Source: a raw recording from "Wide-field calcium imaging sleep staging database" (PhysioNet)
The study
A collection of GCaMP recordings of 12 mice at 16.81 Hz, in 10 s epochs that the authors scored as wake, NREM, REM or artefact. As its name says, it is a database for sleep staging from widefield calcium imaging.

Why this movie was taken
It is one recording of many. This minute was chosen to hold a change of state if there was one, not for what it shows, and may be uneventful. It shows live widefield calcium imaging of the whole dorsal cortex, as processed by the authors; single cells are not resolved. The front of the brain appears to be up; outside the brain is black. Mid-grey is baseline, white +1.3% and black -1.3%, with one contrast throughout. The whole-brain mean appears to have been removed, so shared slow waves are hidden and regions can look opposed. The 504 frames cover 0 to 60 s, each the mean of 2, enlarged 4-fold. Scale and exact genotype are not given; no stimulus is mentioned. Authors' scores: awake 0-10 s, NREM 10-20 s, awake 20-30 s, NREM 30-40 s, awake 40-60 s.

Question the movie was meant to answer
How is relative calcium signal distributed over the dorsal cortex through this minute, and does its pattern or timing differ between epochs scored awake and NREM?

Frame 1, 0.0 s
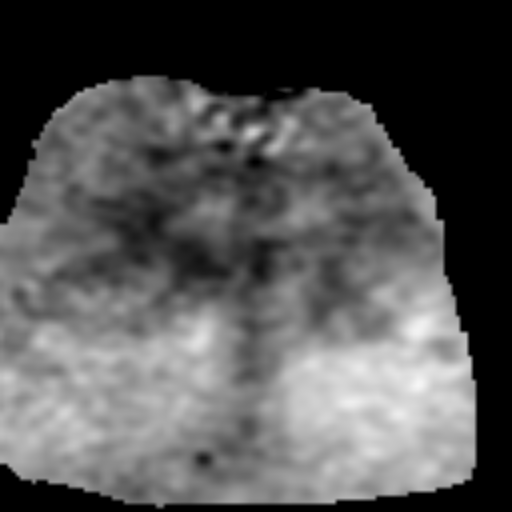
The dorsal cortex of a living mouse is seen from above, both hemispheres together: frontal and motor areas at the front, somatosensory cortex behind and to the sides, retrosplenial cortex along the posterior midline, and visual areas at the back. Its neurons carry GCaMP, which brightens when spiking and synaptic input raise intracellular calcium, so each point pools many cell bodies and much neuropil. In other work, awake cortex shows shifting, area-specific activity, whereas NREM neurons alternate between firing and silence as slow waves that often travel across cortex. This minute tests whether relative activity is arranged or timed differently across short bouts scored awake and NREM.

The cortex is now in an epoch scored awake, with a front-to-back imbalance: posterior cortex, probably visual and neighbouring association areas, sits above baseline in both hemispheres, while central motor and somatosensory territory sits below it, most deeply beside the midline and in one hemisphere. The bilateral match fits callosal and shared thalamic or neuromodulatory drive. Because the brain-wide mean appears removed, the low centre may simply be less active than the back, not silenced. The dim posterior midline probably follows the sagittal sinus, and the sharp frontal speckle is more likely vascular or motion-related than neuronal. One frame cannot establish state.

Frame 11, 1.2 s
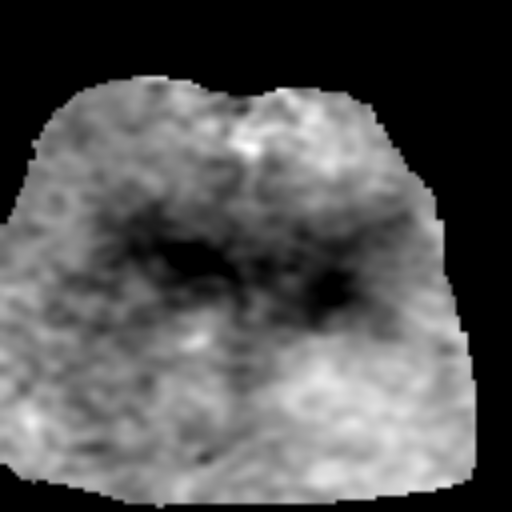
Frontal motor cortex becomes more active relative to the rest, turning the front-to-back imbalance into three zones: raised frontal cortex, a depressed central sensorimotor band and a raised back. The frontal rise is present by 0.4 s, persists, and is stronger in the hemisphere whose posterior cortex also stays high; the other hemisphere's posterior cortex drifts toward baseline. This smooth rise probably reflects secondary motor neurons and their inputs, unlike the sharp midline speckle, which still looks vascular or motion-related.

The medial sensorimotor trough, at first deeper on one side, becomes strongly bilateral. It deepens at 0.6-0.8 s, eases at 1.0 s and deepens again by 1.2 s, staying in place rather than sweeping across cortex. Such sub-second swings fit changing neuronal drive better than slow blood-volume change. Limb and trunk areas may be receiving little movement-related input in a still animal, but no behaviour is shown, and mean removal makes them look lower whenever other regions rise.

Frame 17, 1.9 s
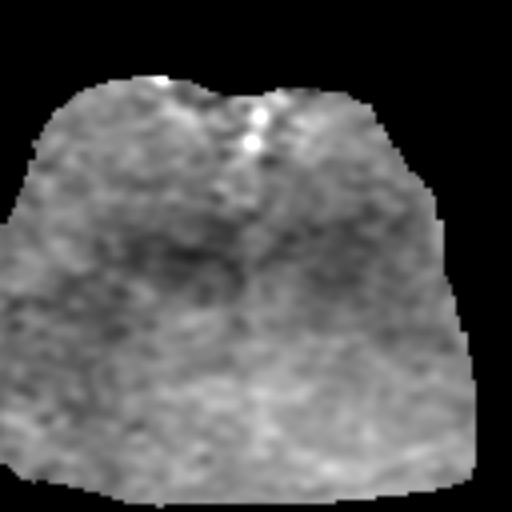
The three-zone imbalance relaxes as sensorimotor cortex in both hemispheres climbs back toward the brain-wide mean. The recovery is uneven: the trough shallows by 1.4 s, partly returns at 1.6 s, and lifts most clearly between 1.8 and 1.9 s. It fades in place on both sides, with no front crossing the cortex, so shared callosal or thalamic drive is a likelier cause than a wave spreading locally.

The frontal rise also subsides, mostly after 1.8 s, so it was a transient of about 1.5 s. Frontal firing may have eased while calcium was cleared from the neurons, but mean removal means part of this opposite movement could be arithmetic. Posterior cortex becomes more even between hemispheres near the midline, while lateral cortex, probably somatosensory, stays mildly low in one hemisphere. The frontal midline spots flare and shift independently of neighbouring cortex, supporting a vascular or motion origin. These changes all fall within one awake-scored epoch, so such swings alone do not mark a state change.

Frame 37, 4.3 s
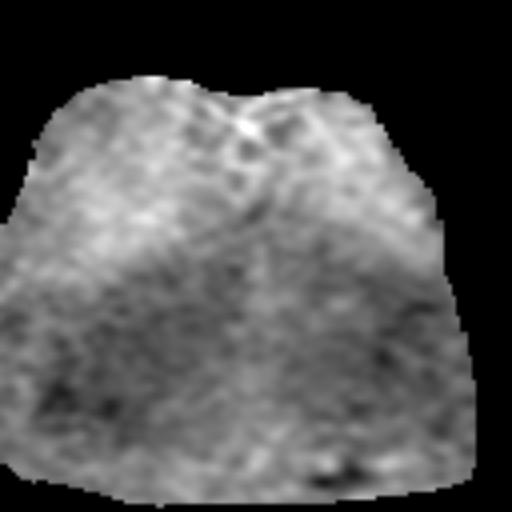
Cortex reverses its front-to-back balance. After the central trough fades by 2.3 s, the relatively inactive zone lies farther forward, in motor cortex of both hemispheres, at 2.7-3.1 s, while the back stays raised. Regional differences nearly flatten at 3.5 s, then frontal and anterolateral cortex climbs on both sides through 3.9 to 4.3 s as posterolateral cortex, probably barrel, parietal and lateral visual areas, falls below the mean. Retrosplenial midline stays nearer baseline.

The raised territory probably includes secondary motor and orofacial sensorimotor areas, so a small face or mouth movement could recruit it, although no behaviour is shown. Its rise on both sides together, over under a second, suits shared callosal or thalamic drive. The forward shift of the low zone could be spread or two separate local lulls. Mean removal may make the posterior fall partly a reflection of the frontal rise. This full reversal still falls within awake scoring, which weakens front-back polarity as a marker of state.

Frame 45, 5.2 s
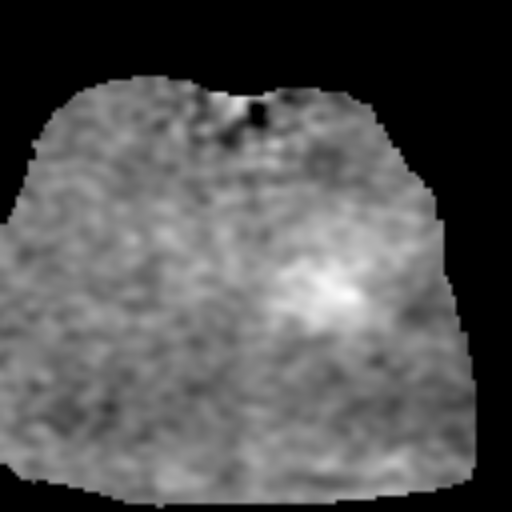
Cortex switches from a two-sided imbalance to a focal, one-sided activation. The frontal and anterolateral rise, with its posterior counterpart, peaks in both hemispheres near 4.4 s, then relaxes through 5.1 s. Before it has fully gone, a patch of central sensorimotor cortex in one hemisphere begins climbing at about 4.8 s, and it is the strongest smooth signal by 5.2 s. It brightens mostly in place, with a weaker extension forward, while the matching area opposite only returns to near the mean.

The patch probably covers hindlimb or forelimb somatosensory cortex and adjoining motor cortex. Its one-sidedness argues against shared neuromodulatory drive and suits thalamic input from the opposite limb, as when that limb twitches or shifts, or a spontaneous local burst; no behaviour is shown to decide. Subtracting one brain-wide mean could not create such a focus, so this is safer evidence of local neuronal activity than the earlier front-back reversals.

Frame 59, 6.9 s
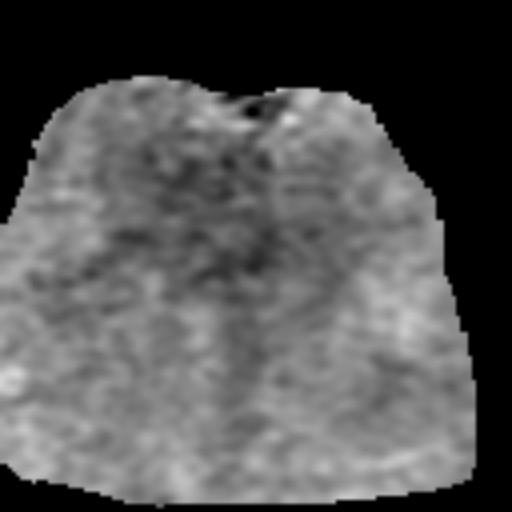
The one-sided sensorimotor burst runs to completion as a local event. It peaks at about 5.5 s, is weaker by 5.8 s, and is almost gone by 6.3 s, about 1.5 s after it began. It fades in place without a travelling front, as expected if a brief volley ends and neurons clear their calcium while GCaMP releases it. At the peak, the matching area opposite is faintly raised, amending my earlier note that it only returned to the mean; callosal axons could carry this weak echo, or both sides may share some input.

After a near-flat moment at 6.3 s, medial frontal and motor cortex drops below the mean, first mainly in the hemisphere opposite the burst at 6.7 s, then on both sides by 6.9 s, while lateral somatosensory cortex is mildly raised. Motor neurons have probably quieted relative to the rest, but the narrow dark strip continuing down the posterior midline follows the probable sinus, so a vascular contribution is likely there. Scoring is still awake.

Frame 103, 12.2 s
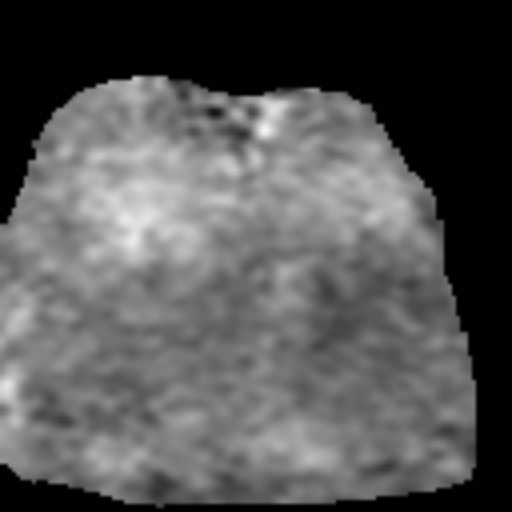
Sensorimotor cortex goes through a deep relative lull late in the awake epoch, leaves it as scoring changes to NREM, and is then interrupted by what looks like a brief movement. The medial frontal dip spreads into motor and sensorimotor cortex of both hemispheres by 7.8 s. From 8.0 to 9.4 s it is strongest farther back, with a focus at the very site of the earlier burst, while posterior cortex is raised. Local neurons there have probably lost input or fallen silent together; mean removal alone cannot explain such a focus. Both sides recover together by 9.9 s.

At 10.4-10.6 s, within two or three frames, the outer rear edge of the opposite hemisphere saturates, sharp dark streaks and spots appear, and that hemisphere's frontolateral cortex drops to about -1%, recovering by 11.3 s. So abrupt and sharp-edged a change fits brain motion, as in a twitch or brief arousal, better than neurons falling silent, though no behaviour is shown. From about 11.6 s frontolateral motor cortex rises on both sides, unequally, by 12.2 s. Movement-related or arousal input could drive this, as could firing resumed after a lull. This epoch may therefore not be unbroken sleep, whatever its score.

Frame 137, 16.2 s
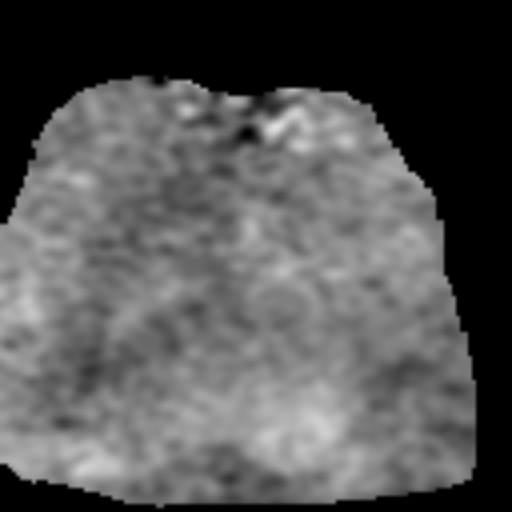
Frontolateral motor cortex completes its rise within the epoch scored NREM as a strong but unequal two-sided activation. It peaks at about 12.7-13.9 s, mainly in the hemisphere opposite the earlier burst, and is almost gone by 14.9 s. The rise stays largely in place, so local recurrent firing, perhaps with thalamic or callosal input, explains it better than a wave crossing cortex. It follows the apparent movement by about 2 s, so movement or a brief arousal may have recruited it. Sensorimotor and parietal cortex behind is lowest near 12.9 s, especially in the burst hemisphere, then recovers as the frontal activity ends.

The posterior edge near the midline, where the large venous sinuses meet, darkens from about 12.0 s, is deepest at 13.4-14.1 s, some 3 s after the apparent movement, and fades slowly. A dark frontal midline strip is clearest near 14.9 s. These sites suit pooled venous blood absorbing light, or slight brain displacement, better than silenced neurons; a delayed blood response to movement or arousal would suit the lag.

By 16.2 s medial frontal cortex of the activated hemisphere is mildly below the mean, and medial visual cortex opposite is raised. This pattern resembles the awake-scored frontal activation at 4.4 s and does not by itself show an NREM slow wave.

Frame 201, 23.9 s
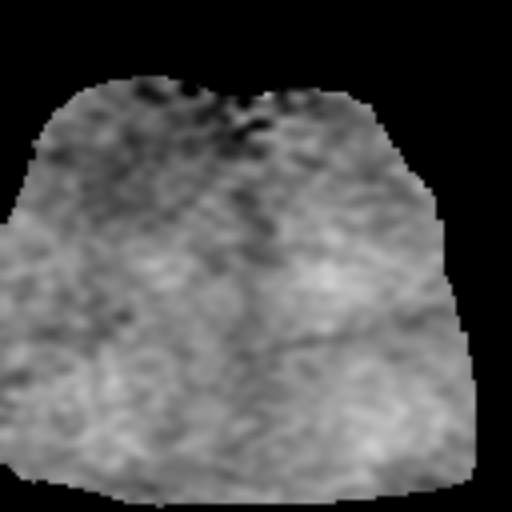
Visual cortex in one hemisphere peaks near 17.5 s, late in the epoch scored NREM, while frontal motor cortex, mainly in the other hemisphere, falls below the mean. Both differences fade, leaving cortex almost even at 18.1-18.3 s. Sensorimotor cortex of both hemispheres then drops into a new lull, deepest at 19.0-19.2 s and gone by about 19.9 s, at the site of the awake-scored lull at 8.7 s, while frontal cortex is mildly raised. The even interval and growth in place suit two local lulls, one after the other, better than a single low-activity phase travelling backward, although weak travel through connected areas is not excluded. Shared callosal or thalamic withdrawal could make both sides fall together.

Regional activity does not switch abruptly at the boundary into awake scoring: a milder, mostly one-sided lateral sensorimotor lull follows at 20.4-21.0 s. From 21.6 s sensorimotor cortex rises, on both sides by 22.5 s, as frontal motor cortex drops, and the pattern persists to 23.9 s with posterolateral cortex also raised. Sensory or movement-related input after arousal may drive this, but no behaviour is shown.

A thin dark branch now meets the darkened midline, probably a vein joining the sinus, so blood-volume change or motion still contaminates the signal.

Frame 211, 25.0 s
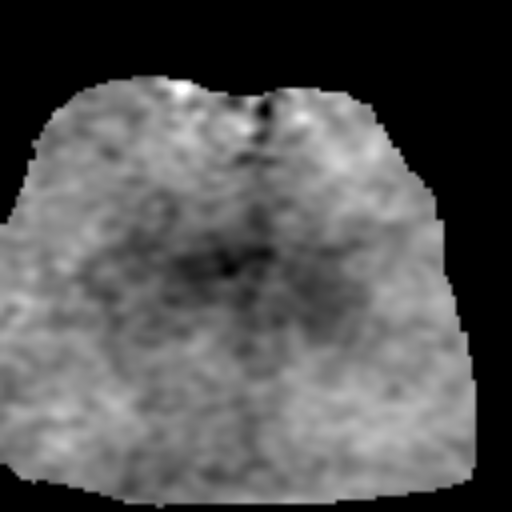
Sensorimotor cortex flips from relatively active to a deep two-sided lull in about a second, restoring the three-zone pattern of 1.2 s. Frontal motor cortex is still low at 24.2 s, mainly in one hemisphere. There the low zone thins at 24.5 s and is found in central sensorimotor cortex by 24.7 s, while frontal cortex recovers and is raised by 25.0 s. This could be a low-activity phase passing from front to back, perhaps relayed between connected areas, or a frontal lull ending as a new one begins. In the other hemisphere the lull emerges largely in place, so shared callosal or thalamic withdrawal of drive may also contribute.

The order resembles the 17.5-19.1 s change scored NREM, yet here the score is awake, so it does not separate the states. Mean removal may exaggerate the frontal rise.

The vein-like branch, present for under a second, is gone by 24.1 s, too brief for most blood-volume changes and so favouring slight brain motion; the sharp midline streak within the lull may be similarly contaminated.

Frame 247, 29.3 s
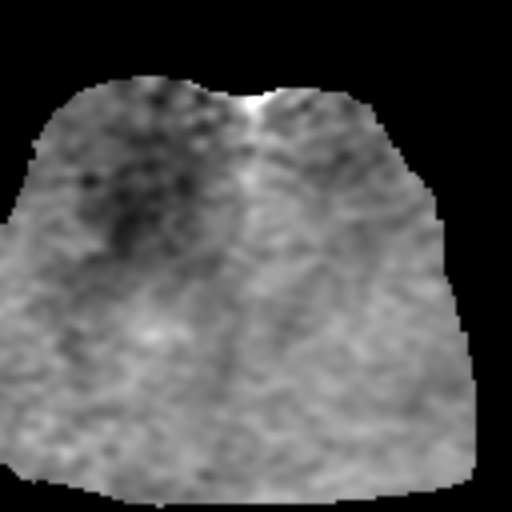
Sensorimotor cortex goes through a second two-sided lull before activity recovers unequally. The trough eases by 25.8 s as the frontal rise ends, then deepens in the same medial territory from 26.5 s and is strong on both sides at 27.2 s. Parietal cortex behind it in one hemisphere is raised but had already peaked near 26.3 s, so mean removal alone does not tie the two together. This return to one place suits a shared thalamic or callosal loop repeatedly losing drive, although awake stillness with little limb input could look similar.

One hemisphere recovers first, from 27.9 s. In the other, the low zone moves forward and sideways into frontolateral motor cortex by 29.3 s, opposite to the order near 24.5 s. This could be a low-activity phase spreading through connected motor areas, or a new local lull as the old one ends. Drowsiness before the NREM-scored epoch is possible, but the score is still awake and similar lulls occurred earlier.

The frontal midline flare, most intense at 27.9-28.6 s, still looks vascular or motion-related.

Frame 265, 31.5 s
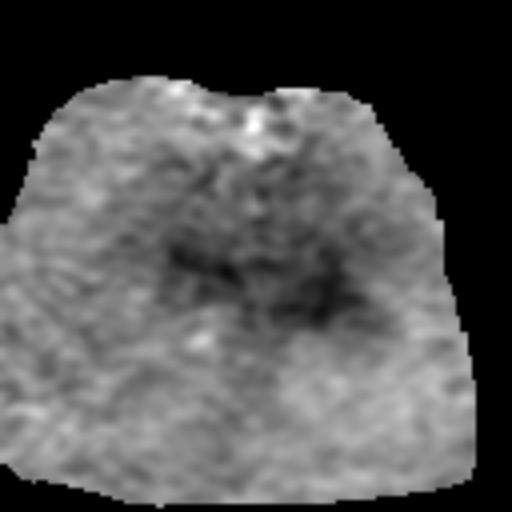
The relative lull gives way from frontal motor cortex of one hemisphere to medial sensorimotor cortex of both, as scoring changes from awake to NREM at 30 s. It is still frontal and one-sided at 29.7-30.1 s, forms an oblique band reaching past the midline by 30.4 s, and concentrates in medial sensorimotor cortex at 30.8 s while visual and parietal cortex opposite is raised. The sensorimotor areas of the two sides start falling within about 0.3 s of each other, so callosal or shared thalamic withdrawal of drive suits them better than a slow crossing from one hemisphere to the other. Front-to-back relay through cortico-cortical axons could link the frontal lull to the sensorimotor one within the first hemisphere, as NREM slow waves can do, but a fading frontal lull overlapping a new medial one would look similar.

The lull eases at 31.1 s in the first hemisphere, then is deep by 31.5 s on both sides, now most in the second, as the first's frontal cortex recovers. Such repeated troughs suit cycling thalamocortical drive, but awake cortex cycled similarly at 0.6-1.2 s, and the front-to-back order also appeared near 24.5 s. The change therefore begins without a pattern unique to NREM.

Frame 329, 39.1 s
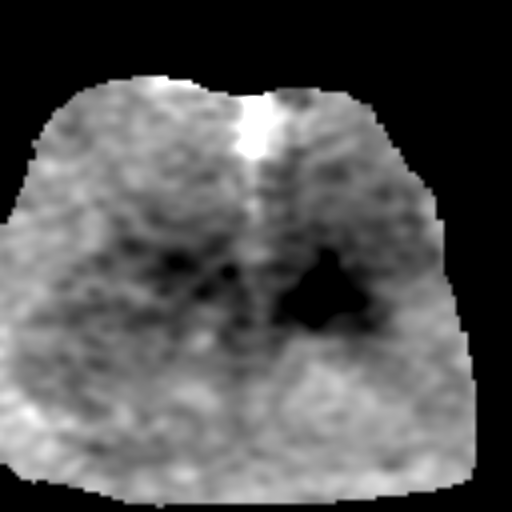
Medial sensorimotor cortex stays in a relative lull through most of the NREM-scored epoch, with only one clear release, and ends in its deepest trough yet. Its two sides deepen together near 32.1 s, nearly recover at 34.2 s, and deepen again at 35.0 and 36.9 s with only shallow easing between, mainly in the second hemisphere. By 39.1 s that side reaches the display limit, at -1.2%. The trough keeps to the same territory, so neurons there probably share thalamocortical and callosal circuits that lose drive together, while each hemisphere varies in depth. The troughs come 2-3 s apart, slower than most of the 0.5-4 Hz slow-wave band described elsewhere (PMC5174115), so they are more likely slow swings in regional balance than individual slow waves.

Visual and parietal cortex of the second hemisphere is raised almost throughout, with bursts at 32.6, 36.2 and 38.0 s. The last coincides with a brief frontal motor dip on both sides and precedes the 39.1 s trough by over a second. Posterior cortex does not rise further with that trough, so mean removal alone does not explain it. A large midline flare accompanies the trough, however, so brain motion or blood change may deepen it, perhaps with arousal near the 40 s awake boundary. Recurrence here is more sustained than before, but not unique to NREM.

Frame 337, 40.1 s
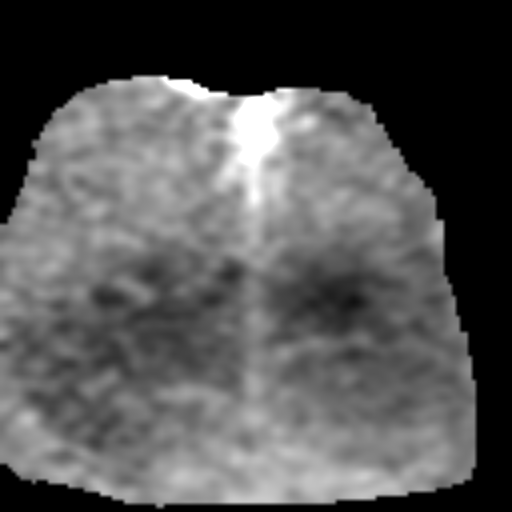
Sensorimotor cortex begins to recover from its deepest trough as a milder lull appears farther back. In the second hemisphere the trough stays at the display limit until about 39.5 s, then eases in place through 40.1 s, as if neurons were regaining thalamocortical or callosal drive. Motor cortex in front also recovers, while parietal and neighbouring visual cortex behind, still raised at 39.7 s, falls below the mean by 40.0-40.1 s. In the first hemisphere the low zone extends backward and sideways from 39.5 s.

This could be a low-activity phase passing backward through connected areas, as in NREM slow waves, or separate lulls overlapping. Mean removal may contribute, but cannot alone lower parietal cortex while motor cortex rises. The change starts before the 40 s awake boundary, without an abrupt switch.

The midline flare, probably vascular or motion-related, lengthens as the trough eases, which weakens my earlier suggestion that it deepened the trough.

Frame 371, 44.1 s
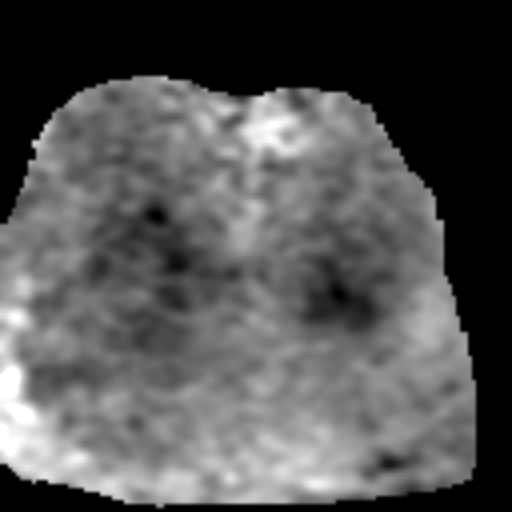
Sensorimotor cortex briefly evens out, then falls back into a deep two-sided lull inside the epoch scored awake. The old trough spreads thin into parietal cortex by 40.8-41.4 s, while frontolateral motor cortex of the first hemisphere rises mildly, peaking near 41.4 s. Only faint paired lows remain at 42.1-42.8 s. By 43.4 s the lull is strong again, deepest in the second hemisphere where the 39.1 s trough lay, so the same neurons probably lost thalamocortical or callosal drive again. It returns with little midline flare, further separating flare from trough, and its depth under awake scoring weakens recurrent lulls as a mark of NREM.

At 43.7-43.8 s the first hemisphere's outer rear edge abruptly saturates and a dark spot appears at the back of the second. Then, by 44.1 s, the first's low zone extends forward into frontolateral cortex, while the second's stays put. This is the combination seen at 10.5 s under NREM scoring, so it probably marks another brain movement, as with a twitch or arousal, and the forward extension may be partly motion rather than neurons falling quiet. No behaviour is shown.

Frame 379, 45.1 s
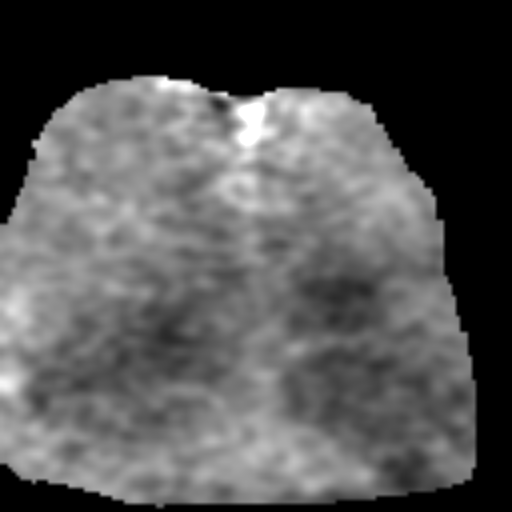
The relative lull moves backward through cortex in about a second, but differently in each hemisphere. In the first, the low zone is in motor and sensorimotor cortex at 44.1-44.3 s, spreads back at 44.5 s and lies in parietal and neighbouring posterolateral cortex by 45.0-45.1 s, as motor cortex recovers. In the second, the sensorimotor trough weakens but stays, while a separate low patch emerges behind it from 44.6 s, with a paler strip between them by 45.1 s. A low-activity phase relayed through cortico-cortical axons would suit the first hemisphere; the second looks more like a new local lull, perhaps from withdrawn thalamic or callosal drive.

Retrosplenial and medial visual cortex stays near or above the mean, so the lull is selective. Mean removal may add to the frontal recovery. This front-to-back order, again under awake scoring, resembles NREM slow-wave travel without identifying NREM.

The outer-edge flare decays over the same second, from saturated at 44.1 s to slight by 45.1 s, while a dark spot stays at the back edge. Recovery of frontolateral cortex from the apparent movement may therefore contribute to the seeming backward shift in the first hemisphere.

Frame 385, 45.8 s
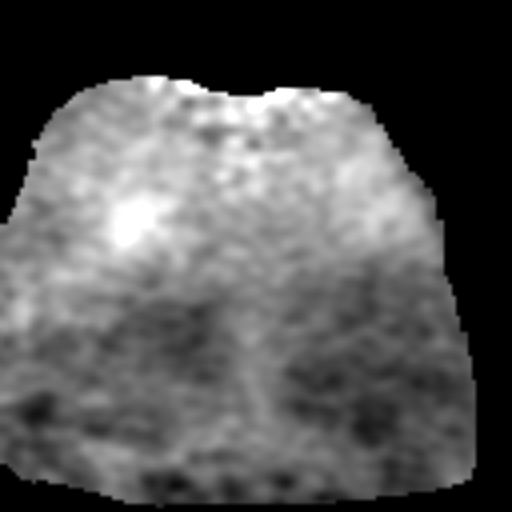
Frontolateral cortex becomes active in both hemispheres, with an intense focus in the first, as the relative lull settles across the back. The focus starts as a broad, faint rise at 45.2-45.3 s, then steepens after 45.6 s and reaches the display limit by 45.7-45.8 s. It grows in place, so local neurons were probably recruited by recurrent excitation once thalamic or cortical input arrived. The area is probably forelimb or orofacial sensorimotor cortex, so a small movement could drive it, as could firing resuming after the lull that passed backward from here. The matching area opposite rises more weakly and broadly, which suits callosal or shared drive.

In the second hemisphere, the sensorimotor trough eases while the patch behind it deepens. Medial visual cortex also loses its earlier rise. Mean removal may exaggerate this posterior fall but cannot create the focus. The small dark spots along the back edge look vascular or motion-related.

The pattern closely matches the activation near 4.4 s, scored awake, and the one near 12.9 s, scored NREM. As with the latter, it comes about 2 s after signs of brain motion, which favours a movement or arousal trigger without showing one.

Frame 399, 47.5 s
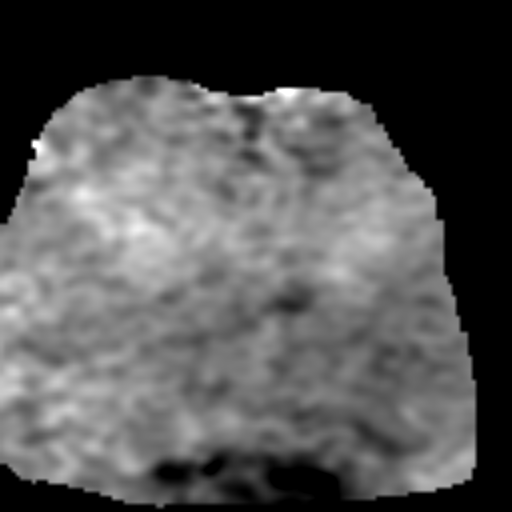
Frontolateral cortex of the first hemisphere passes its activation toward the midline before the whole event dies away. The intense focus softens after 45.8 s while the raised area broadens, and by 46.6-46.9 s it reaches medial motor and sensorimotor cortex, where the lulls had recurred. The other hemisphere also gains a broader, weaker rise extending inward. Neurons at the focus probably recruited neighbours through horizontal and cortico-cortical axons, with callosal or shared thalamic drive engaging the other side; a second, medial input arriving later would look similar. By 47.5 s only a faint rise remains, about 2 s after onset, as firing ends and calcium is cleared.

Posterior cortex recovers as the front subsides, sooner in the first hemisphere, so mean removal may contribute but cannot explain the unequal timing.

The dark spots along the back edge grow into a near-continuous band that outlasts the activation, favouring venous blood or sustained motion over neuronal silence. Scoring remains awake.

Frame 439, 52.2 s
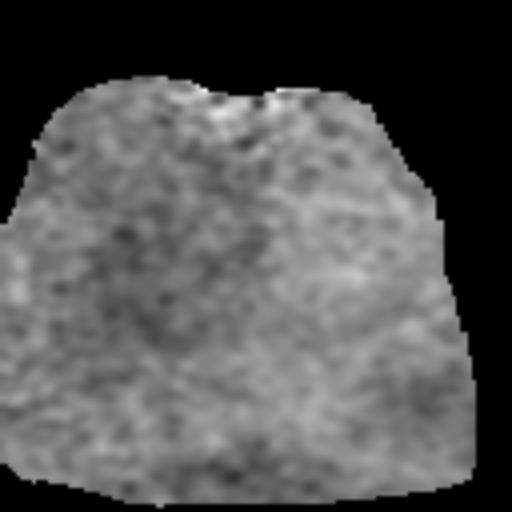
Cortex is interrupted by another apparent brain movement, settles into a longer front-back imbalance, then tips into a difference between hemispheres. For two frames at 47.6-47.7 s, sharp dark streaks run along the posterior midline and the lateral edges flare; so brief and sharp-edged a change fits a twitch or startle moving the brain, not neurons. By 48.3 s a low band spans central and parietal cortex on both sides, and by 49.0-49.9 s it lies slightly farther back, while frontal motor cortex is raised bilaterally. It stays there until about 50.4 s, then shrinks in the second hemisphere to posterolateral cortex, probably lateral visual areas, by 51.4 s. Such a held position is unlike a single NREM slow wave travelling backward; sustained motor activity after movement is one possible cause. Mean removal may deepen the posterior low.

The frontal rise fades first in the first hemisphere, while the second's frontolateral sensorimotor cortex peaks at 51.4-51.9 s. By 52.2 s the first hemisphere's motor and frontolateral cortex is in a broad lull with no matching trough opposite, so local or one-sided thalamic drive probably changed. Scoring remains awake.

The dark posterior band fades gradually over several seconds, still partly present near 51 s, fitting a slow venous change more than a brief jolt.

